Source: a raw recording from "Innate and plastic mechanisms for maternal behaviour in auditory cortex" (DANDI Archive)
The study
Mouse pups away from the nest emit ultrasonic distress calls, and virgin females can learn to retrieve them while co-housed with a mother and litter. The authors imaged calcium in excitatory or inhibitory auditory cortex neurons of female mice (naive virgins, co-housed virgins, mothers) during pure tones, recorded pup calls, and calls morphed to be faster or slower.

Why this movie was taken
It is one of many recordings made to compare responses across sounds and animals; it was not chosen for what it shows and may be uneventful. The animal is a pup-experienced (co-housed) virgin C57BL/6 female, left auditory cortex in vivo. Two-photon imaging of a calcium indicator (type not recorded) in excitatory neurons; a cell brightens as calcium rises with firing. Calls with changed inter-syllable intervals were played, but sound times are not stored, so no change can be tied to a particular call. One grey panel, about 3.9 frames/s, 0-59.14 s, an excerpt (raw frames 974-1207 of 1220). Running mean of 3 frames (0.8 s), light smoothing, fixed contrast, gamma 0.7; no correction for motion or bleaching. Scale not recorded; the picture may be rotated or mirrored.

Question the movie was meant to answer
Which excitatory neurons, if any, change in calcium while tempo-morphed pup calls are played, when, and how strongly?

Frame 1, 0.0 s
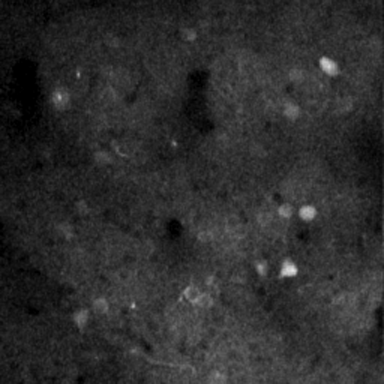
Excitatory neurons of the left auditory cortex carry a calcium indicator here, in a virgin female that has lived with a mother and litter. When such a neuron fires, calcium enters through voltage-gated channels and is then pumped out or buffered, so its soma brightens quickly and dims over a second or so or longer, depending on the indicator. The experiment asks which of these cells respond when the rhythm of pup calls is altered. In other auditory cortex recordings, responses to sound are typically sparse and vary from trial to trial.

At the outset a few somata stand out against a dim felt of neuropil, the mixed axons and dendrites around them: an angular, probably pyramidal cell with a fainter neighbour, a round pair nearby, and a distant isolated oval cell. The brightest are filled throughout, which could mean high calcium or indicator that has entered the nucleus, as in strongly expressing or unhealthy cells; one frame cannot separate these. A fainter cell keeps a dark centre, as expected when indicator stays out of the nucleus. Thin processes, probably dendrites or axons, cross the neuropil, and the unlabelled dark gaps are probably blood vessels. This frame is therefore a baseline, and only later changes will reveal firing.

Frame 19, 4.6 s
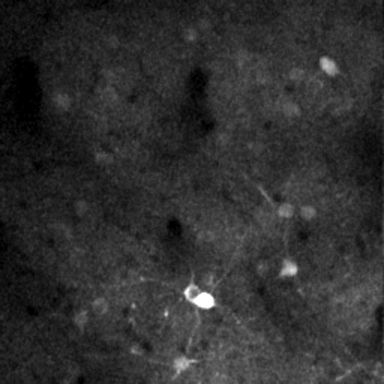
Two touching excitatory neurons, barely above the neuropil at the start, have now fired strongly. One brightened first, at about 3.1 s, as a ring around an unlabelled nucleus, then partly dimmed by 3.8 s. By 4.6 s it surged past the display limit while its neighbour lit up as a ring and a multipolar cell below them brightened. This looks like a modest burst followed by a larger one, with calcium adding to what had not yet been cleared. Thin processes around the pair brightened too, probably dendrites into which spikes propagated back. The near-simultaneous rise suggests shared input, perhaps sound-driven or spontaneous, but does not show that the cells are connected. Focus drift is unlikely, because other somata kept their places.

Meanwhile the brighter round cell and the angular cell's faint neighbour dimmed gradually, so some of their initial brightness was probably calcium left from earlier firing. The distant oval cell barely changed, which leaves its brightness unexplained.

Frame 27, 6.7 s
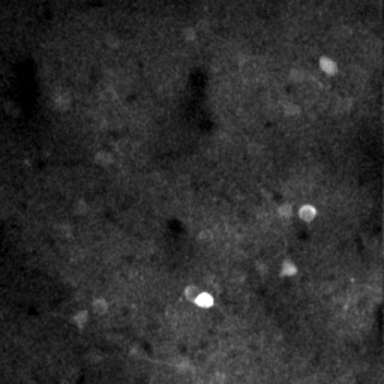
The burst around the touching pair is now being cleared, while a different excitatory neuron fires. The round cell that was the brighter of its pair at the start had faded below its partner by 5.9 s, then brightened steeply by 6.4 s and stayed high at 6.7 s. It brightened mainly as a rim around a darker centre, so calcium is reported first in the cytoplasm; whether the nucleus holds indicator cannot be told from one onset. Its partner did not rise with it, so activation differs even between adjacent cells. A triangular cell on the far side of the touching pair also brightened briefly and weakly near 5.9 s.

In the earlier group, the thin processes had largely faded by 5.4–5.9 s, and the ring-shaped neighbour and the multipolar cell dimmed too. Thin dendrites probably clear calcium faster because they have more membrane per volume. The brightest soma still exceeds the display limit, so its decay is hidden and further firing cannot be excluded. The staggered timing could reflect different sound preferences or spontaneous activity.

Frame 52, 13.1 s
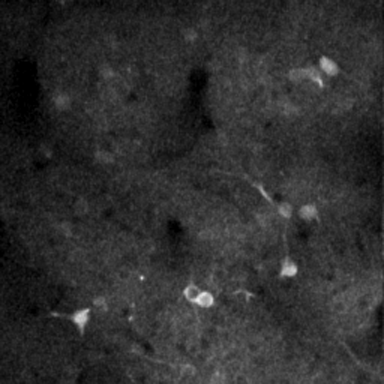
Several excitatory neurons become active together by the end of this stretch, after a brief wave of activity and a slower clearance. Near 7.6 s the neuropil brightens by about a tenth across the field and fades within about a second, as a shared volley of input would produce; the dark vessels do not brighten with it, though slight tissue movement follows. The brighter round cell fires again then, higher at 8 s than at 6.7 s. It then fades, as the bright member of the touching pair does over about 7.7–11.0 s. Such slow decay suggests residual firing or slow calcium clearance or indicator kinetics.

The triangular cell beyond the pair, which brightened weakly at 9.7 s, fires strongly by 12.0 s, filling its soma and processes, and is already dimming by 13.1 s. By then both touching cells have brightened again as rims, repeating their earlier co-activation and strengthening the case for shared input. The angular cell also brightens with a thin process rising from it, probably a dendrite, and an elongated cell against the oval cell lights at its edge. Other process segments light up without a clearly active soma, so their parent cells may lie outside the focal plane. The oval cell itself stays steady, arguing against a field-wide focus change. Whether sound drove this is unknown.

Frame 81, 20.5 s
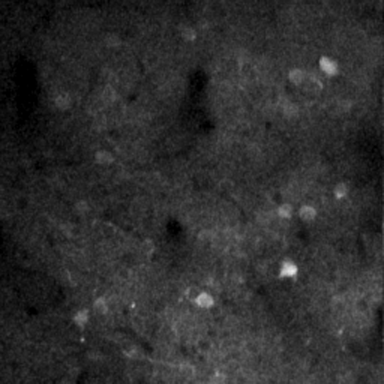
The active group breaks up here, with each excitatory neuron following its own course. The elongated cell against the oval cell fills its soma, peaks near 13.8 s and clears over about three seconds. In the touching pair, the ring-shaped cell brightens again at 15.6 s while its partner dims. The partner then fires by 16.9 s, briefly passes the display limit near 17.5 s and stays fairly high through 19.2 s as the ring cell fades. Any input they share therefore does not fully control their firing, which weakens the earlier case.

The triangular cell dips at 14.3 s, fires again from 15.6 to 17.9 s with its process lit, then clears to a faint soma. The angular cell also rises and falls repeatedly, most strongly near 19.7 s, its ascending process brightening at 15.6 and 19.2 s, which suggests recurrent bursts. Others join singly: a cell beside the round pair near 16.9 s, another neighbour of the oval cell at 17.9 s, and one beyond the round pair by 20.2 s.

Short processes flare near the touching pair at 14.3–15.6 s and near the triangular cell at 17.9 s, probably dendrites of out-of-plane neurons or local dendritic events. Without sound times, responses to calls cannot be separated from spontaneous firing.

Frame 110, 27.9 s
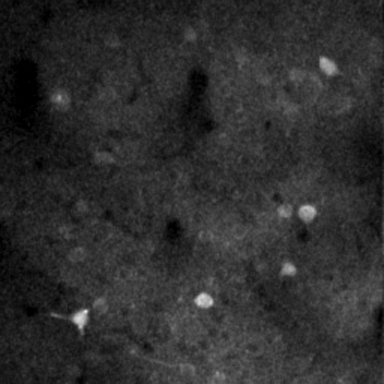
Individual excitatory neurons fire in successive bursts here rather than as one group. The brighter cell of the touching pair shows a clear rim by 23.0 s and passes the display limit by about 23.3 s. It eases slightly at 25.3 s, surges again by 26.6 s, then dims by 27.9 s, so repeated spiking probably outpaced calcium clearance. The rim gives way to a filled soma as the burst clears, as after its burst at 4.6 s, so the nucleus probably holds some indicator that lags the cytoplasm. Its neighbour stays comparatively faint, further weakening the case for shared drive.

The triangular cell brightens from 21.8 s, clears over the next two seconds, then fires again near 26.2 s and 27.6 s with its process filled, probably by back-propagating spikes. The brighter round cell rises sharply as a rim at 25.3 s and declines slowly, while its partner stays low. The angular cell rises modestly at that time, then fades. A cell beside the large vessel brightens at 24.1 s, dims, and brightens as strongly again by 27.4 s.

Thin processes below the touching pair light at 24.1–25.3 s, their parent cell uncertain. Call-evoked and spontaneous firing remain inseparable.

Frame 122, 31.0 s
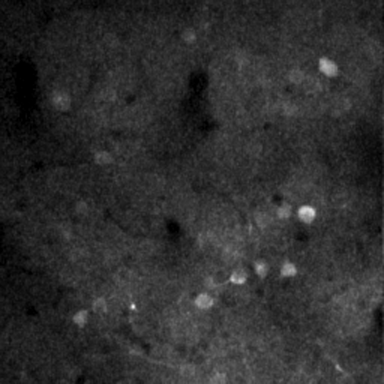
Activity passes from the triangular cell to other excitatory neurons here. The triangular cell clears from 28.4 s, losing its bright process by 29.4 s, while the bright soma between it and the angular cell fades more slowly. The brighter round cell dips by 29.4 s, then rises from 30.0 s and is strong at 30.5–31.0 s, so it has probably fired again while its partner stays low.

By 31.0 s, a neuron near the angular cell lights abruptly as a rim with a thin process, probably a dendrite, and the angular cell's faint neighbour brightens too. This could reflect shared input, but one co-activation is weak evidence.

Near the triangular cell, a curved process brightens at 29.4–30.0 s and fades by 30.5 s, leaving an intense spot, perhaps a dendrite or axon turning out of the plane. Vessel and soma outlines change slightly around 29.4 s, so a small focus shift may contribute to this appearance and some dimming, but not readily to the abrupt rise at 31.0 s.

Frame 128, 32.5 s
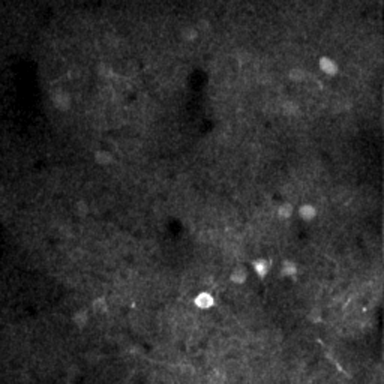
Excitatory neurons near the angular cell fire in quick succession here, and a separate burst follows. The rim-shaped neuron that lit at 31.0 s stays strong with its process until about 31.5 s, then dims steadily. The angular cell's neighbour, faint until now, brightens steeply by 31.5 s with a descending process, probably a dendrite reached by back-propagating spikes. That process fades by 32.3 s while the soma stays bright, again consistent with faster clearance in thin branches. The overlapping rises modestly support shared input, yet the angular cell does not join them.

The soma between the triangular and angular cells is the brighter member of the touching pair, in the same place as in its bursts near 4.6 and 24 s. Steady through 32.0 s, it rises slightly at 32.3 s and surges past the display limit at 32.5 s as a rim around its nucleus, so it probably fired another strong burst. The brighter round cell and triangular cell decline meanwhile. Fine processes also light in distant neuropil by 32.5 s; the tissue barely moves then, so activity is as likely a cause as focus.

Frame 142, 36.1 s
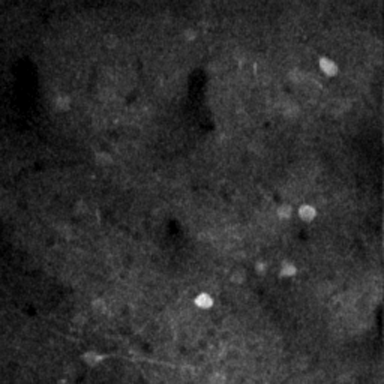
The brighter member of the touching pair, between the triangular and angular cells, is now clearing the calcium from its strong burst. It stays beyond the display limit through 34.8 s, so renewed firing there would be hidden, then eases by 36.1 s. Its dark centre at 32.5 s has filled in, as it did while its earlier bursts cleared. That recurrence fits some indicator in the nucleus reporting calcium later than the cytoplasm, although signal from cytoplasm above and below the plane could contribute.

The angular cell's neighbour fades steadily from 33.0 s, whereas the angular cell brightens modestly by 35.6 s, again separating their activity. The brighter round cell rises at 34.3 s, dips, then rises as a rim at 36.1 s, probably from repeated spiking, while its partner stays low.

From about 35.8 s another soma brightens steeply at one end of a long process that was already faintly visible. The tissue is nearly still at that moment, so this is probably a neuron firing rather than one moved into focus.

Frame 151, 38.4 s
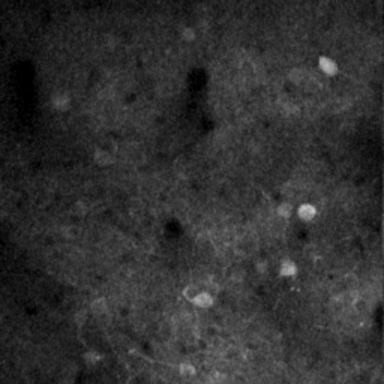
A small excitatory neuron at the far end of the long process fires briefly here while the strong burst beside the angular cell keeps clearing. Its soma is faint at 36.9 s, bright by 37.4–37.6 s, and a weak rim by 38.4 s. The tissue jumps briefly near 37 s, but the soma stays bright after the jump and then decays, as calcium would. The soma at the process's opposite end, which appeared at 36.1 s, is dimming meanwhile. The process runs between the two, but which cell owns it is unclear and contact is not shown. Branching processes near them show at 37.9 s, perhaps active dendrites.

The neuron that burst at 32.5 s dims steadily. At 38.4 s the curved outline against it is its touching partner, the ring-shaped cell, brightening again around its dark nucleus, so the two once more follow separate courses.

The brighter round cell dips by 37.6 s and recovers by 38.4 s, the angular cell brightens, and fine processes and neuropil lighten across much of the field. With the tissue back in place by then, this looks like a joint rise in activity more than a focus change.

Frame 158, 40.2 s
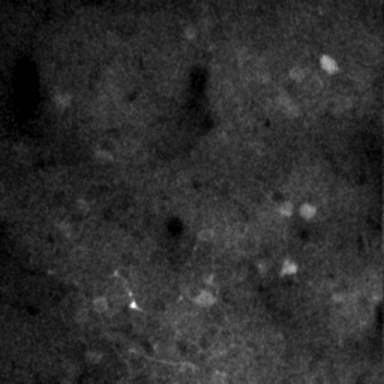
The angular excitatory neuron probably fires another short burst within a wave of activity: its soma brightens through 38.9 s, while the process rising toward the round pair lights at 38.7–39.4 s and fades by about 39.7 s, as the soma begins to dim. Back-propagating spikes followed by clearance in the thin dendrite would explain this. The neuropil peaks across the field near 38.9 s, about a tenth above its usual level, and falls back within about a second, consistent with input reaching many cells at once. The ring-shaped cell of the touching pair peaks at 38.7 s with it, while its partner keeps dimming. The brighter round cell declines from 38.7 s, so members of this wave soon separate.

A beaded process ending in an intense spot emerges by 39.4 s between the burst neuron and a faint rim-shaped cell, and is bright at 40.2 s. The spot is much smaller than nearby somata and flared at the same site near 18 and 30 s, so it is probably a recurrently active dendrite turning through the plane, its parent cell unseen.

The ring cell has faded by about 39.7 s. The tissue then shifts slightly and faint somatic rims emerge elsewhere, so focus may contribute to those late changes.

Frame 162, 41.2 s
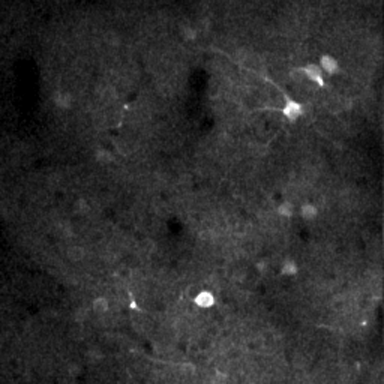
Three excitatory neurons fire in near-synchrony here. The neuron that burst at 32.5 s fires again: its rim brightens at 40.5 s and passes the display limit by 41.0 s, around a still darker centre. The same cell looked filled while its last burst cleared, and its earlier bursts also began as rims and then filled. So the change probably reflects slower calcium reporting in the nucleus than in the cytoplasm, rather than focus.

A multipolar neuron near the oval cell, only a haze before, brightens from 40.7 s and then lights two long processes, probably dendrites invaded by back-propagating spikes. The elongated cell beside the oval cell, active near 13–14 s, brightens after a short process at its edge, perhaps its proximal dendrite, although averaging over 0.8 s blurs such order.

The angular cell and round pair dim instead, so any shared drive is selective. Distant processes also emerge and the oval cell changes outline slightly, but a focus shift hardly explains these steep, sustained rises. The beaded process fades while its spot persists.

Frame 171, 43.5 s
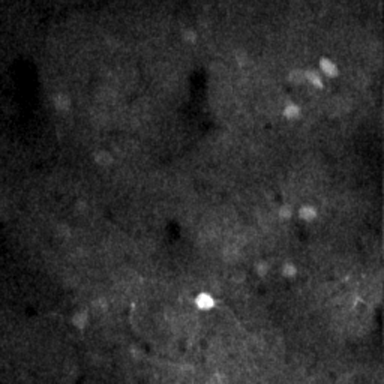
The neuron that burst at 32.5 s and again near 41 s probably fires once more. It dims through 43.0 s, then passes the display limit by 43.5 s as a thin process lights at its edge, perhaps a dendrite invaded by back-propagating spikes, though a focus shift at that moment could have exposed it. Its dark centre is gone, but saturation or the shift could hide it, so nuclear calcium need not have risen.

The multipolar neuron is clearing its burst: its long processes fade by 42.0–42.5 s, while the soma is still bright at 43.0 s, again consistent with faster clearance in thin dendrites. Focus is steady over those seconds, which favours that reading. The elongated soma beside the oval cell dims too, so the three neurons that fired together now diverge. The brighter round cell rises modestly from 42.8 s while its partner stays low.

At 43.5 s vessel and soma outlines change, so the multipolar soma's last drop, the fading spot and the branching process emerging in distant neuropil may partly reflect focus.

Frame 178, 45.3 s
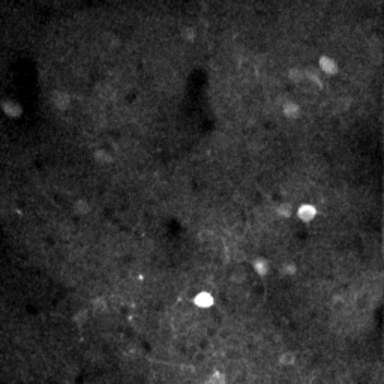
Firing passes here from one excitatory neuron to the next. The neuron that burst again at 43.5 s stays past the display limit, so its clearance is hidden. Two thin processes leaving it are clearest around 43.8–44.0 s and lost by 44.5 s, as back-propagating spikes and fast dendritic clearance would produce. However, the triangular cell and a branching process in distant neuropil appear and fade over the same moments, so a focus shift that reversed by about 44.5 s could explain both losses.

The brighter round cell then fires: it brightens steeply by 44.5 s, mainly as a rim, and keeps rising to 45.3 s while its partner changes little. Continued brightening after the shift argues for calcium entry. At 45.1–45.3 s the angular cell's neighbour probably follows, with a thin process descending from it as in its burst near 31.5 s, while the cell next to it stays dim.

A soma beside the large vessel emerges around 44.5 s and also keeps brightening to 45.3 s with focus restored, so it is probably firing too. Several bright spots that appear at the same time are more ambiguous.

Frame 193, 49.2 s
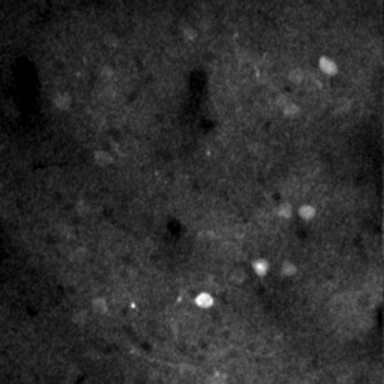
Three excitatory neurites or neurons near the burst neuron switch on almost together, and then the whole group clears. By 46.1 s the angular cell's neighbour has brightened further, its descending process still lit, and the angular cell rises modestly, unlike at 31–33 s, when it stayed out. A small triangular element beside the burst neuron lights at the same time with a tapering process, at the site that flared near 14 s. It is much smaller than nearby somata, so it is probably a dendritic branch point or the edge of an out-of-plane cell.

The brighter round cell declines steadily from about 46.6 s to near its partner's level. Fine processes around both flare at 46.6 s and are largely gone by 47.1 s, perhaps brief dendritic activity, with little somatic rise in the partner. The neighbour's process fades by 48.6 s while its soma stays bright, again suggesting faster dendritic clearance. The burst neuron drops below the display limit by 49.2 s, so its latest burst is finally clearing.

The soma beside the large vessel fades gradually over about three seconds, as calcium clearance would produce; the steady oval cell and still tissue argue against a focus change.

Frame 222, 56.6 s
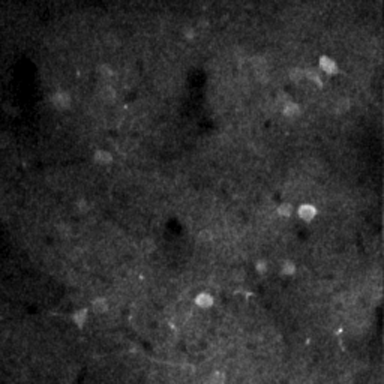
A broad joint rise of excitatory neurons interrupts the staggered firing here. A neuron between the large vessel and the triangular cell leads, lighting with fine processes at about 50 s. Between about 51 and 52.5 s it brightens again more strongly while the burst neuron, the angular cell, its neighbour, the brighter round cell and somata beside the large vessel also rise. The oval cell and the round cell's partner do not, and the tissue is nearly still. So this is probably shared input reaching many but not all cells, rather than a focus shift.

The group then separates. The burst neuron, high at 51.7 s, fires more strongly at 54.0 s and falls below the display limit by 56.6 s. The triangular cell fires with that second surge, brightest near 54.6 s with its processes filled, probably dendrites carrying back-propagating spikes. The angular cell declines after 54.0 s while its neighbour fades, and the leading neuron clears by 54.0 s. By 56.6 s the brighter round cell surges as a rim while its partner stays low, so activation remains cell-specific.

A hooked process near the triangular cell's faint rim-shaped neighbour flares around 51.7 s, and other short segments appear by 56.6 s, probably local dendritic activity. The order does not reveal whether calls drove it.

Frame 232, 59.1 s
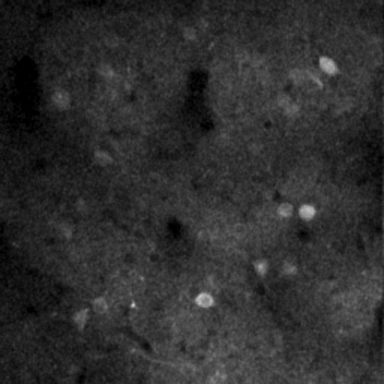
The brighter round cell completes a strong burst and begins clearing its calcium as the excerpt ends. It passes the display limit at about 57 s, brightest along one side of its rim, then declines steadily to 59.1 s while its partner stays low. The burst neuron dims until about 58.2 s and then brightens as a rim by 59.1 s, the form its earlier bursts took at onset. The angular cell's neighbour also rises from about 58.4 s, while the angular cell itself stays at its lowest level. So the burst neuron and that neighbour may be resuming firing.

The T-shaped process between the burst neuron and the angular cell fades with the distant bright spots around 57.9 s and is essentially gone by 58.4 s. It fades gradually at a site that also lit near 13 s, and the tissue barely moves, so calcium clearance is more likely than a focus shift.

Across the excerpt, a few excitatory neurons fire strongly and repeatedly, mostly on separate schedules but with occasional joint onsets. Without sound times, this shows active cells, not tempo-selective ones.

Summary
Excitatory auditory cortex neurons admit calcium when they spike, then pump it out or buffer it, so repeated brightening reports repeated bursts. Here a sparse set fired strongly, mostly on separate schedules, with joint onsets near 4.5, 12–13, 31, 38–39, 40.5 and 51–52 s. The neuropil also brightened across the field near 7.6 and 38.9 s. Two touching neurons fired together at 4.6 and 13 s but diverged afterwards. The brighter member, which never moved from its place, is the later "burst neuron": it passed the display limit near 4.6, 17.5, 23.3–27, 32.5, 41, 43.5–49, 51 and 54 s, and was rising again as a rim at 59.1 s. The ring-shaped member rose again only near 15.4 and, weakly, 38.7 s. The triangular cell burst near 12, 15–18, 22, 26–28 and 54.6 s. The brighter round cell fired near 6.5, 8, 25, 31, 36.5, 38.7, 45, 52 and 57 s while its adjacent partner stayed low. The angular cell's neighbour fired at 31–33, 45–48 and 52 s, and the multipolar neuron near the oval cell at 41 s. The angular cell ended at about a third of its starting brightness; the oval cell slipped slightly over the first 10 s and was then steady. One clear focus shift, at 43.5–44.3 s, and smaller movements make some brief processes uncertain.

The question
The movie answers this partly. It shows which excitatory neurons changed and when: the burst neuron (faint at 0.0 s, beyond the display limit at 43.5 s, a rim at 59.1 s), the brighter round cell (dim at 20.5 s, beyond the limit near 46 and 57 s), the angular cell and its neighbour, the triangular cell, and the multipolar neuron and the elongated cell beside the oval cell (still bright at 43.5 s). Strength can only be ranked, because the display saturates, gamma is applied and motion is uncorrected. Whether altered call tempo drove any of this is not answered: without sound times, evoked and spontaneous firing cannot be separated. In auditory cortex, repeats of one sound recruit different sparse ensembles (PMC12685297), so one excerpt could not show tuning.

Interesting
1. Adjacent neurons often fire independently: one round cell bursts repeatedly beside a silent partner, and the touching pair separates after 13 s. In two other recordings of the same mouse and apparently the same field, the ring-shaped cell fires strongly while the burst neuron is nearly quiet. This could reflect different sound preferences or private inputs within a shared local circuit. I am confident of the divergence but not of its cause. Correlating motion-corrected, neuropil-subtracted traces across sound-aligned trials and silence would test it.

2. Thin processes often dim before their somata, as beside the angular cell's neighbour near 32 and 48 s and the multipolar neuron near 42 s, when focus was steady. The burst neuron and brighter round cell also begin most bursts as a rim and fill in over about two to four seconds. This fits fast clearance in thin branches after back-propagating spikes and slower reporting in the nucleus. Confidence is moderate, because out-of-plane cytoplasm can fill a soma's centre. Faster, volumetric imaging with a calcium-insensitive second label would separate these.

3. The oval cell stays bright here without clear transients, yet it is not silent: in both other recordings it surges past the display limit and takes over ten seconds to dim. Its slight fall at the start may be the tail of an earlier event, and its filled, slow signal fits strong expression; nucleus-filled cells can respond less (PMC9699699). The angular cell may be firing less or drifting out of focus. Confidence in these causes is low. Lifetime or ratiometric calcium imaging, plus a z-stack, could distinguish them.

